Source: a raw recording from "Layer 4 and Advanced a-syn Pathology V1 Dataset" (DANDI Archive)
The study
Alpha-synuclein preformed fibrils, which seed Lewy-like aggregates, were injected into mouse primary visual cortex (V1), and neuronal calcium was later imaged there in vivo: layer 4 at 3-6 months, and an advanced stage at 11-13 months.

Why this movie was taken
It is one of many recordings in the advanced-stage set, not chosen for what it shows, and may be uneventful. Live Thy1-jRGECO1a mouse 1222, 11 months after injection; the file does not say whether it received fibrils or was a control. Two-photon imaging of V1. jRGECO1a, a red calcium indicator in excitatory neurons, brightens when they fire and does not label aggregates. Left: fluorescence, fixed contrast. Right: dF/F of the same field against each pixel's 30th percentile in this clip, black 0% to white +45%; fine speckle is noise, embossed edges are tissue motion. Visual stimulation run (DG, read as drifting gratings); stimulus times not stored. Excerpt of raw frames 610-1209 of 1500 at 10 Hz, 4 averaged per frame (0.4 s), 0-59.6 s, rigidly aligned (largest shift 1 px) and smoothed in time and space, so brief or faint events may be blurred. Scale not recorded; orientation may be rotated or mirrored.

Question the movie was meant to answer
Does calcium signal in V1 excitatory neurons change during the visual stimulation run, and if so where, when and in how many cells?

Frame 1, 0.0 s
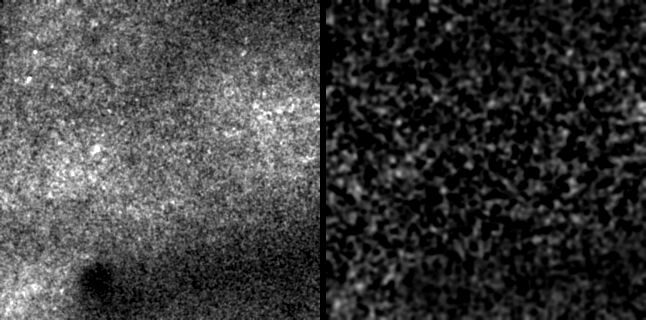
The tissue is the primary visual cortex of an aged mouse, where excitatory neurons carry jRGECO1a under the Thy1 promoter. When such a neuron fires, voltage-gated channels admit calcium, the sensor binds it and brightens, and the signal decays over some hundreds of milliseconds as calcium is pumped out. In healthy V1, drifting gratings drive orientation-tuned subsets of these cells, relayed from the thalamus largely through layer 4, while inhibitory neurons, unlabelled here, restrain them. The run probes whether that responsiveness is visible eleven months after injection; this animal's treatment is unknown, and the sensor cannot show aggregates.

At the start, the labelled tissue is mostly diffuse neuropil, the mesh of dendrites and axons, with scattered bright puncta, a few small rings and no large, distinct cell bodies. The puncta could be small somata, processes cut across, lipofuscin in old cortex, or jRGECO1a held in lysosomes, where it is known to accumulate and stop responding to calcium (PMC4846379; seen in Thy1 lines, PMC6181368). The round unlabelled gap is probably a blood vessel seen end-on, and the dim territory beside it probably lies in the shadow of an overlying vessel.

The neurons appear close to baseline: dF/F is fine speckle across the field, with no cell-shaped transient standing clear of noise. Weak or sparse firing could still be hidden, and whether a grating is on screen is unknown.

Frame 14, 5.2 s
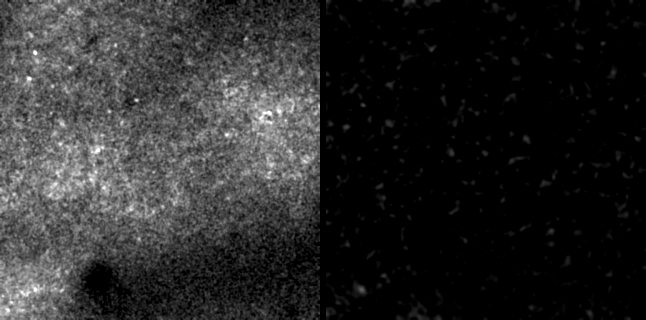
One small structure, probably a neuron or a stretch of dendrite, fires briefly. In the labelled tissue bordering the dim territory, a spot brightens from 1.2 s, peaks at 2.0 to 2.4 s about a third above its surroundings, with a faint arc beside it, and is gone by 3.6 s. It also brightens in the fluorescence itself, and a rise and fall over a second or two suits a short burst loading the sensor with calcium, which is then cleared. A single event could equally be slight axial movement, and without stimulus times it cannot be called a grating response. A second spot above the vessel gap lasts only from 0.8 to 1.6 s.

The neuropil also changes as a whole: it rises to 3.6 s, then by 5.2 s falls about 8% below its usual level. The fall is nearly the same fraction in every labelled region, and the fine pattern of rings, puncta and small dark spots stays in place, so a change of focus is not needed to explain it. Calcium probably drops together in many axons and dendrites, as when a shared input ends. No group of cell bodies has switched on.

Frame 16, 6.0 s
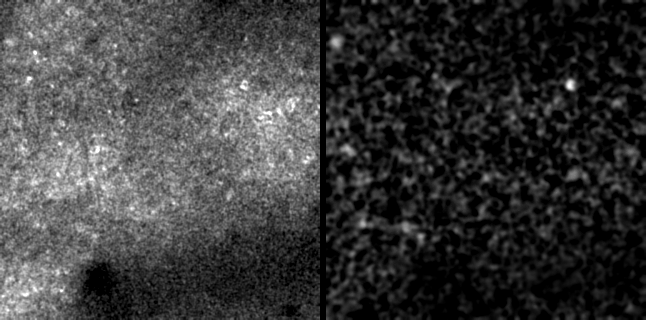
One small cell or process in the brightest neuropil probably fires here. A compact spot appears at 5.6 s and strengthens by 6.0 s to become the clearest signal in the field, and in the fluorescence a tiny bright ring or cluster emerges at the same place. A rise over two successive frames suits calcium building up during a short burst. A ring could be cytoplasmic sensor around a nucleus that excludes it, but this one is small enough to be a process cut across.

The neuropil as a whole climbs from its low point back to about baseline in the same 0.8 s. The tissue's fine pattern is the same before and after, so this is more probably calcium returning to many axons and dendrites together than a plane coming back into focus. The bright structure therefore need not have been carried into view, although a single event cannot exclude small movement. Weaker spots at the field's edge begin over the same frames, as if several processes share the rising input. No group of cell bodies responds.

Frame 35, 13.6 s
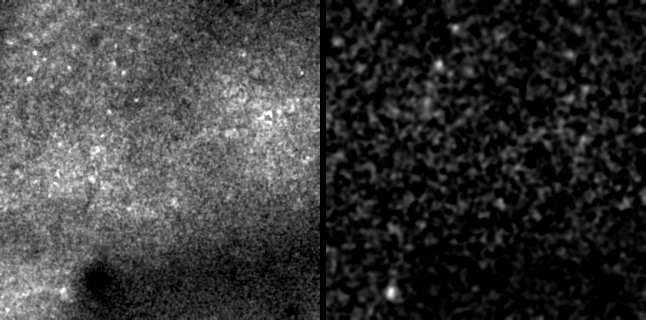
Activity stays sparse and moves from one small structure to another, over a neuropil that is almost flat, within about 2% of baseline. The candidate in the brightest neuropil is gone by 7.2 s, ring included, as a short burst cleared of calcium would be.

At 9.6 s two spots appear on the flank of that neuropil nearer the dim territory, one on a short beaded row of puncta that shows in the fluorescence and is gone by 11.2 s. This is probably a varicose axon or spiny dendrite filling with calcium, or briefly entering the plane. A single spot at 8.4 s lasts under a second. Two others last longer and overlap: one at the field's edge is raised from 11.6 to 13.2 s, and one between the neuropil patches from 12.0 to 12.8 s.

The structure beside the vessel gap is the most sustained: it is raised from 11.6 s and builds to its peak at 13.6 s. Two seconds of growing signal suggests continued firing rather than one spike, though movement of the vessel could shift it. An upper-neuropil punctum joins at 13.2 to 13.6 s. These structures do not rise together, so nothing here identifies a grating response.

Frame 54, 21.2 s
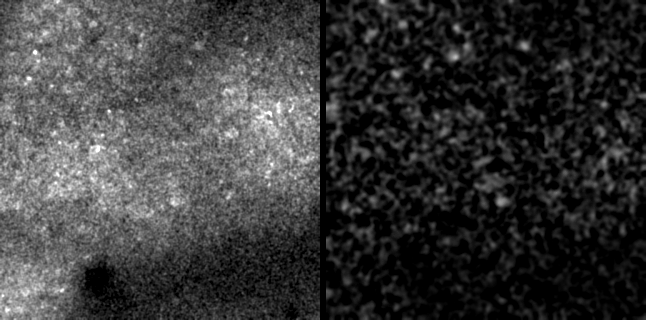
The labelled neurons stay mostly near baseline, with isolated small structures brightening. The structure beside the vessel gap clears by 14.4 s, although its faint punctum remains. One on the near flank of the brightest neuropil brightens from 14.0 to 14.8 s.

The neuropil then dips as a whole, to about 6% below baseline at 17.2 s, and is back by 18.0 s. As at 5.2 s the fine pattern of the tissue does not change with it, so a brief, shared fall in axonal and dendritic calcium is the better reading.

At 18.8 s one compact punctum in the neuropil patch opposite the brightest neuropil stands out sharply, then is gone by 20.0 s. A persistent bright ring nearby then brightens, peaks at 20.4 s and fades by 21.2 s. It keeps its ring shape throughout, so it could be a small soma with an unlabelled nucleus, or a process cut across, loading with calcium.

At 21.2 s the spot bordering the dim territory is raised again, at the place that brightened near 2.4 s, so the same structure is probably recurrently active. No group of cells rises together, so no grating response is evident.

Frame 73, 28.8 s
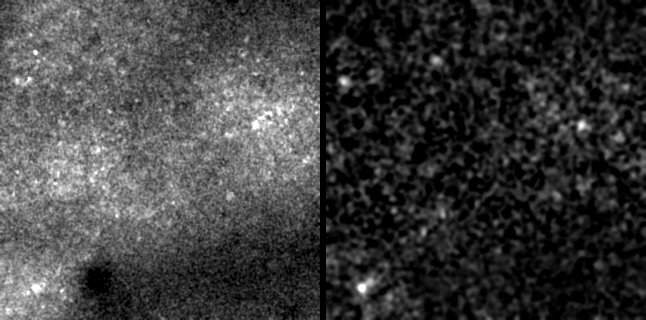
The neuropil swings twice, and groups of small structures brighten with its rises. It climbs to about 5% above baseline by 23.2 s, falls to 8% below by 25.6 s, and rebounds to 4% above by 27.2 s. The tissue's fine pattern holds through the swing, so shared input loading many axons and dendrites with calcium is more likely than a plane moving in and out of focus.

Around 22.4 to 23.2 s several puncta in the upper neuropil brighten together. As the neuropil falls, one compact structure beside the opposite neuropil patch flares at 24.0 to 24.8 s, against the trend; a local calcium load fits. At 26.4 to 27.6 s, with the rebound, two strong puncta in the upper neuropil and a third above the brightest neuropil light up, with weaker ones near the field's edge. Boutons, dendrites or small somata driven by common input would do this.

At 28.8 s a fresh set takes over: one structure beyond the vessel gap, a compact spot beside the dark-centred ring of the brightest cluster, and one at the field's edge. They remain isolated structures rather than a population of large cell bodies, and without stimulus times none can be assigned to a grating.

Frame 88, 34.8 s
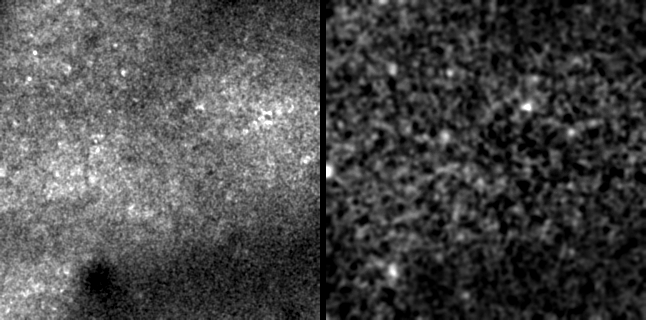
The neuropil now shows a rhythm. After its rises at 23.2 and 27.2 s it peaks again at 31.2 s, about 4% above baseline, dips by 32.8 s and is climbing again by 34.8 s. Peaks about four seconds apart suit a repeated drive, such as successive grating presentations, better than chance movement, but with stimulus times missing this is only probable. In layer 2/3 of mouse V1, neuropil answers drifting gratings more reliably than neighbouring cell bodies (PMC5519560).

The small structures lit at 28.8 s decay at different rates. The one beyond the vessel gap is weak by 29.6 s, while the spot in the brightest neuropil peaks then; both are near baseline by 30.8 s. Several others, including one on the near flank of that neuropil and one between it and the dim territory, are up together at 29.2 to 29.6 s. Separate calcium loads cleared in turn fit this better than one shift of the plane.

One upper-neuropil punctum rises with the 31.2 s peak. By 34.4 to 34.8 s new puncta appear on the flanks of both neuropil patches, beside the gap and at the field's edge. No large cell bodies respond together.

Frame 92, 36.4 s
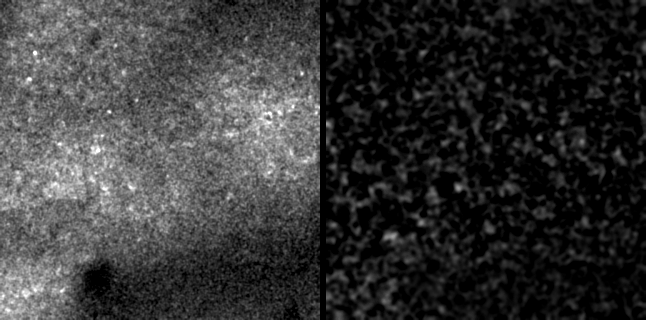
The shared neuropil signal peaks and subsides. It is highest at 35.2 s, about 8% above baseline and four seconds after the last peak, then falls back to about baseline by 36.4 s. The dark spot in the upper neuropil keeps its contrast, and the fine pattern does not change with the fall, so calcium is probably clearing from many axons and dendrites as a common input ends. That strengthens the case that the rise at 34.8 s was shared input.

The small structures that stood out lose their brightness in a staggered order. The one beside the vessel gap fades first, by 35.2 s, while the spot on the near flank of the brightest neuropil and two puncta in the upper neuropil peak then. One of those two is the punctum that rose at 31.2 s, so it seems to follow the same rhythm as the neuropil. All are at or near baseline by 36.4 s. Brief calcium loads cleared at different rates would give this sequence.

No large cell bodies switch on. A repeated visual drive now looks plausible, but stimulus times are needed to call it a grating response.

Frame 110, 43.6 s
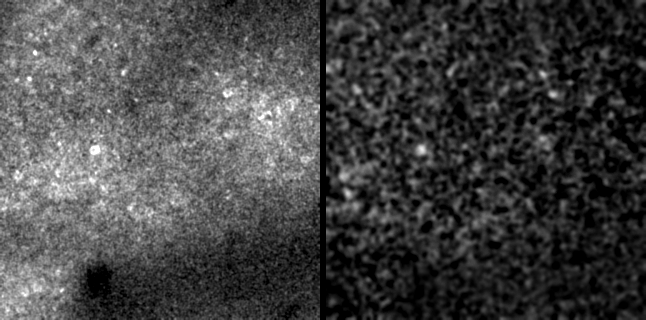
One small structure is now a stronger candidate for repeated firing. The bright ring in the neuropil patch across from the brightest neuropil, raised at 20.4 and weakly at 32.4 s, flares at 37.6 s, is near baseline from 38.8 to 42.4 s, then brightens again at 43.6 s. Its first rise comes while the surrounding neuropil is at its lowest, about 7% below baseline, so a field-wide gain change cannot explain it; a local calcium load can. It keeps its ring shape, so it could be a small soma with an unlabelled nucleus, or a process cut across.

The neuropil rises to 39.2 s, dips between 41 and 43 s, and rises again to 43.6 s, roughly holding its four-second spacing from the 35.2 s peak. The beat is not perfect, with a smaller peak at 42.0 s.

Other candidates take turns: one punctum above the brightest neuropil's flank at 40.4 s, where one stood out at 22.4 s; two more at 41.6 s that fade by 42.4 s; then one on the near flank of the brightest neuropil. By 43.6 s a neighbouring small ring is brighter instead. No group of large cell bodies responds together.

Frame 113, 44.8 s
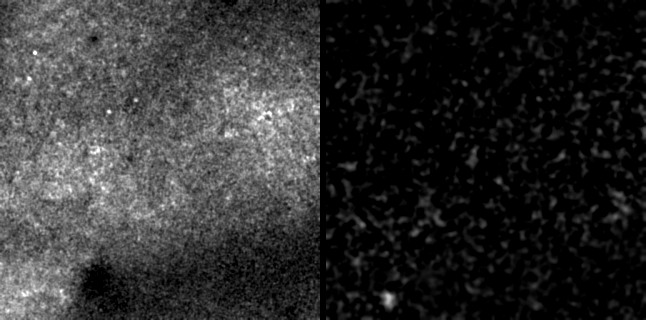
The shared neuropil signal falls again, from about 4% above baseline at 43.6 s to 4% below by 44.8 s, and the candidate for repeated firing subsides with it. Its ring is bright at 43.6 s, weaker at 44.0 s and back to its usual faint brightness by 44.8 s, with the dark centre still visible. Calcium clearance alone would do this, so the case for repeated firing stands. The small dark spot in the upper neuropil does look sharper by 44.8 s, so a slight focus change may accompany the fall, though earlier falls came without one.

Several compact puncta stay bright while the neuropil dims around them, so their own signal does not follow neuropil calcium; lysosomal sensor or lipofuscin would behave this way. It also argues against a simple change in illumination or detection, which would dim them too.

One structure runs against the fall: beside the vessel gap, a spot appears at 44.0 s and strengthens through 44.8 s, at the place that brightened from 11.6 to 13.6 s. The gap's outline hardly changes, so a second local calcium load is the likelier reading. No large cell bodies respond together.

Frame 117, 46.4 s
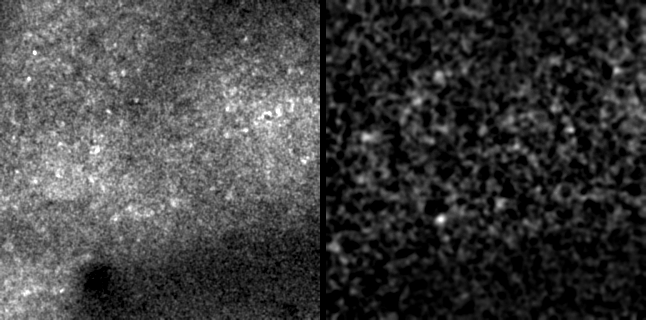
The neuropil signal recovers across the field, probably because many axons and dendrites take up calcium together again. It is lowest at 45.2 s, about 6% below baseline, then climbs through 46.4 s to about 2% above, as it has after earlier dips. The dark spot in the upper neuropil softens and the vessel gap's edge shifts slightly over the same second, so a small movement probably accompanies this particular rise. Such changes have not gone with the rises in general, so movement is unlikely to be their cause.

The ring that is my candidate for repeated firing keeps its shape without a clear dF/F rise; it does not simply follow the neuropil. The spot beside the vessel gap fades by 45.6 s. It lasted just over a second and occupied a place that had brightened before, so a local calcium load remains reasonable, with vessel movement an alternative.

The best new activity candidate lies at the end of a beaded row of puncta: it appears at 46.0 s and is strongest at 46.4 s, about 40% above its surroundings, as a bouton or dendrite filling with calcium might. No large cell bodies respond together.

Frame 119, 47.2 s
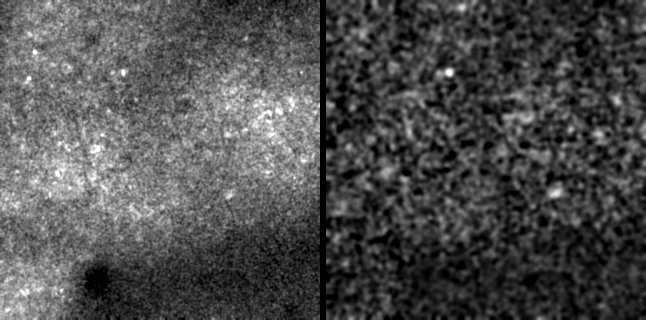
The neuropil reaches another shared peak, about 7% above baseline at 47.2 s and close to four seconds after the last, and two small structures brighten strongly with it. Calcium probably rises together in many axons and dendrites.

The punctum at the end of the beaded row fades by 46.8 s and is lost by 47.2 s, as calcium clearance from a bouton would produce, although a thin forked process becomes clearer nearby and slight movement may contribute.

In the upper neuropil, one punctum is raised at 46.4 s, a close neighbour joins it by 46.8 s, and by 47.2 s the neighbour dominates as the first fades. The neighbour is the punctum that also rose with the neuropil peaks at 31.2 and 35.2 s, so it now looks repeatedly driven by the same event. Between the brightest neuropil and the dim territory, another compact structure builds over both frames, where one was raised at 29.6 s. Both fit short bursts at fixed places better than new tissue entering the plane.

No large cell bodies respond together, and the timing of any grating is still unknown.

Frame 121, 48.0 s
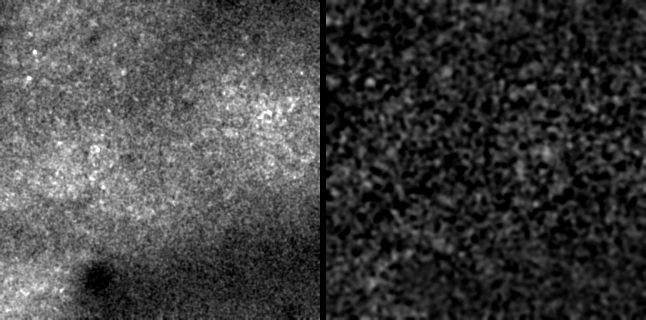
The two small activity candidates lose their signal in a staggered order while the shared neuropil signal subsides, to about 3% above baseline by 48.0 s. The compact structure between the brightest neuropil and the dim territory is already weaker by 47.6 s and is lost in the fluorescence by 48.0 s. The upper-neuropil punctum stays bright through 47.6 s, then drops to a faint trace. Calcium pumped out after separate short bursts would give such a sequence.

The vessel gap keeps its size within a small margin, so nothing clearly shows the plane moving. The neuropil's partial fall is more simply read as calcium clearing after a common input. Defocus could still add to the punctum's abrupt drop. Two persistent puncta at the edge of the upper neuropil stay bright throughout, as lysosomal sensor or lipofuscin would.

A weak patch on the flank of the brightest neuropil remains at 48.0 s, too faint to call firing. No large cell bodies respond together.

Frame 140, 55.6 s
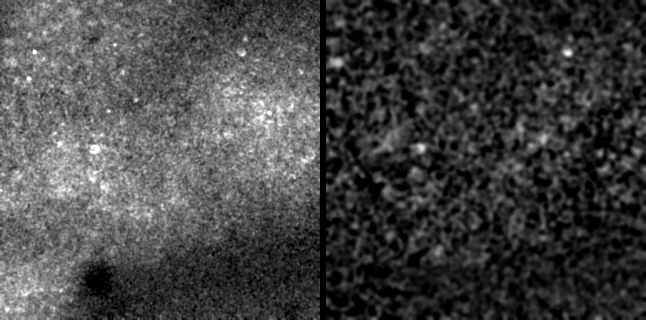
The ring in the neuropil patch across from the brightest neuropil, my repeated-firing candidate, gives its strongest signal yet. Unremarkable through 51.2 s, it flares from 52.0 to 52.8 s as a compact, filled spot, falls to near baseline by 53.6 s and rises more weakly by 55.6 s. Neuropil was as bright at 48.0 s without such a flare, so a calcium load, as from a burst, is the best reading.

The flare is not alone. At 52.4 to 52.8 s, as neuropil peaks about 5% above baseline, a row of beads leading toward the brightest neuropil lights up, with a spot at the field's edge and one above that neuropil. The row is probably a varicose axon or spiny dendrite loaded with calcium along its length.

Two other structures, on the near flank of the brightest neuropil and between it and the dim territory, rise and fall together: both are up from 48.8 to 50.8 s and again near 54.4 s, and down at 52.0 and 55.6 s. They were also up together at 29.6 s. Shared input, or one branching neuron, would couple them. Neuropil peaks again at 55.6 s, and a small rounded structure above the brightest neuropil brightens. No large group of cell bodies responds.

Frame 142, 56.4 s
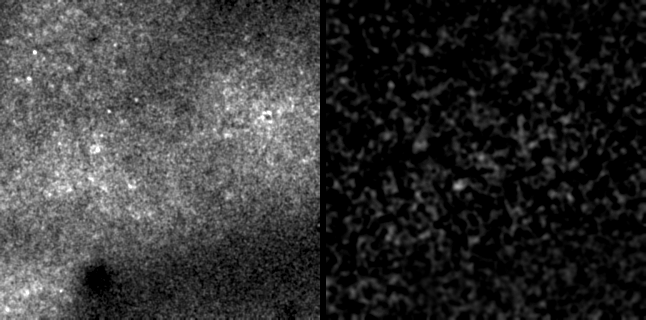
The shared neuropil signal subsides once more, from its 55.6 s peak to about 2% below baseline by 56.4 s. This is a modest fall, and the labelled tissue keeps its pattern: the brightest cluster holds its dark-centred ring, now slightly clearer. Calcium clearing from many axons and dendrites after a common input explains this without moving the plane.

The small rounded structure above the brightest neuropil dims at 56.0 s and is lost from the fluorescence by 56.4 s, as clearance after a brief burst would give, though defocus could add to it. The repeated-firing candidate stays raised at 56.0 s while neuropil falls, then weakens to a faint trace with its ring still visible. That lag suits a local calcium load being cleared, so it remains a strong candidate.

A thin oblique streak toward the brightest neuropil shows only at 56.0 s, perhaps a dendrite loading with calcium. A compact punctum on the flank of the opposite neuropil patch appears at 56.4 s, against the fall; it occupies the place that flared at 24.4 s, also while neuropil was falling, so it is probably a structure active again rather than one newly in focus. No large cell bodies respond together.

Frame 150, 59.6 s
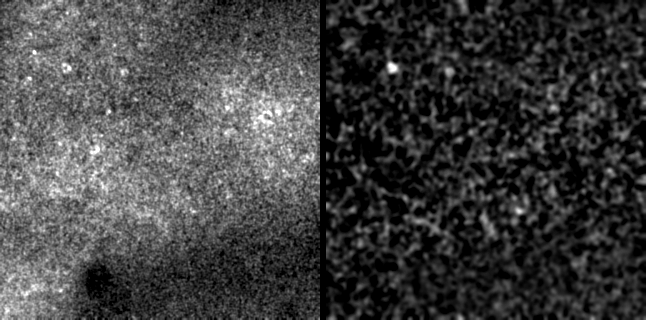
One small structure in the upper neuropil gives one of the clearest activity signals of the excerpt. It is faint at 58.0 s, bright by 58.8 s and still raised at 59.6 s, when the fluorescence shows a tiny ring. The same place flared at 26.8, 35.2 and 49.6 s, so a small soma or dendrite is probably firing repeatedly. A neighbour rises from 58.0 s and is fading by 59.6 s, so the two do not follow one signal. It is the punctum that has risen with neuropil peaks since 31.2 s. Others take brief turns: one at the field's edge, one beyond the vessel gap that also flared at 28.8 s, then the coupled pair beside the brightest neuropil at 58.8 s.

Neuropil recovers gradually over the same seconds, to about 3% above baseline, four seconds after its 55.6 s peak. The ring across from the brightest neuropil stays quiet.

Over the excerpt, the neuropil repeatedly rises and falls across the whole field, with a beat near four seconds that is clearest after 23 s, and a few small structures keep time with it while others fire on their own. A repeated visual drive is the likeliest cause, but no coordinated group of large cell bodies is seen, and without stimulus times it stays unproven.

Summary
Thy1-driven jRGECO1a reports calcium entering excitatory neurons when they fire; in healthy V1, gratings would recruit orientation-tuned subsets. Here the labelled tissue is mostly neuropil with puncta and small rings, without large, clear cell bodies. Its main event is shared: neuropil calcium rises and falls across the whole field, between about 8% below and 8% above baseline. From 23 s the peaks come roughly every 4 s (23.2, 27.2, 31.2, 35.2, 39.2, 43.6, 47.2, 52.4, 55.6 s), with troughs at 5.2, 17.2, 25.6, 32.8, 37.2, 45.2 and 53.6 s. The fraction is similar in every labelled region and the tissue's fine pattern hardly changes, so focus shifts are unlikely to cause it; steady puncta do not follow it, so illumination or gain cannot.

On top of this, dozens of small structures brighten by about 30 to 55% for one to two seconds, a minority of them repeatedly. A ring across from the brightest neuropil flares at 20.4, 37.6, 43.6, 52.0 to 52.8 and 55.6 s. At 52.4 s a beaded process lights up along its length.

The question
The movie answers this partly. Calcium signal does change: throughout the neuropil, and in roughly 50 small places, about a third of them more than once, which cannot be confidently counted as cells. Some follow the 4 s rhythm, chiefly an upper-neuropil punctum (31.2, 35.2, 47.2, 50.8, 58.4 s), a coupled pair beside the brightest neuropil (49.2 to 50.4, 54.4, 58.8 s) and a structure at the field's edge.

Whether gratings cause the changes is likely but not proven, because stimulus times are missing. In favour, a beat near 4.0 s is clear in two other grating runs of this set, one from this mouse; it is weaker in a third, absent in a fourth and absent in one spontaneous run. In layer 2/3 of mouse V1, neuropil answers drifting gratings more reliably than cell bodies (PMC5519560). A small stray-light contribution from the screen cannot be excluded here. With treatment unknown, the movie says nothing about α-synuclein's effect.

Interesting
1. The rhythmic structures do not peak together. The pair beside the brightest neuropil leads the neuropil by about a second, and the structure at the field's edge trails it. Different boutons, dendrites or small somata could prefer different parts of a repeated stimulus; that is a guess. Logged stimulus onsets and directions would test it.

2. The coupled pair rises and falls together although its members lie far apart in the field, and both are up at 29.6, 50.0, 54.4 and 58.8 s. They could belong to one branching neuron or share an input. Confidence is moderate; a depth stack tracing the processes, with a calcium-insensitive second label, would separate these from movement.

3. Large cell bodies are missing, while averaging over time reveals many small rings, and several puncta stay bright and unresponsive. The plane could lie among dendrites or small somata; the steady puncta could be lipofuscin or jRGECO1a in lysosomes (PMC4846379, PMC6181368). Cell loss is possible but not shown. Depth stacks, spectral imaging and staining for NeuN, LAMP-1 and phosphorylated α-synuclein, with controls, would distinguish these.

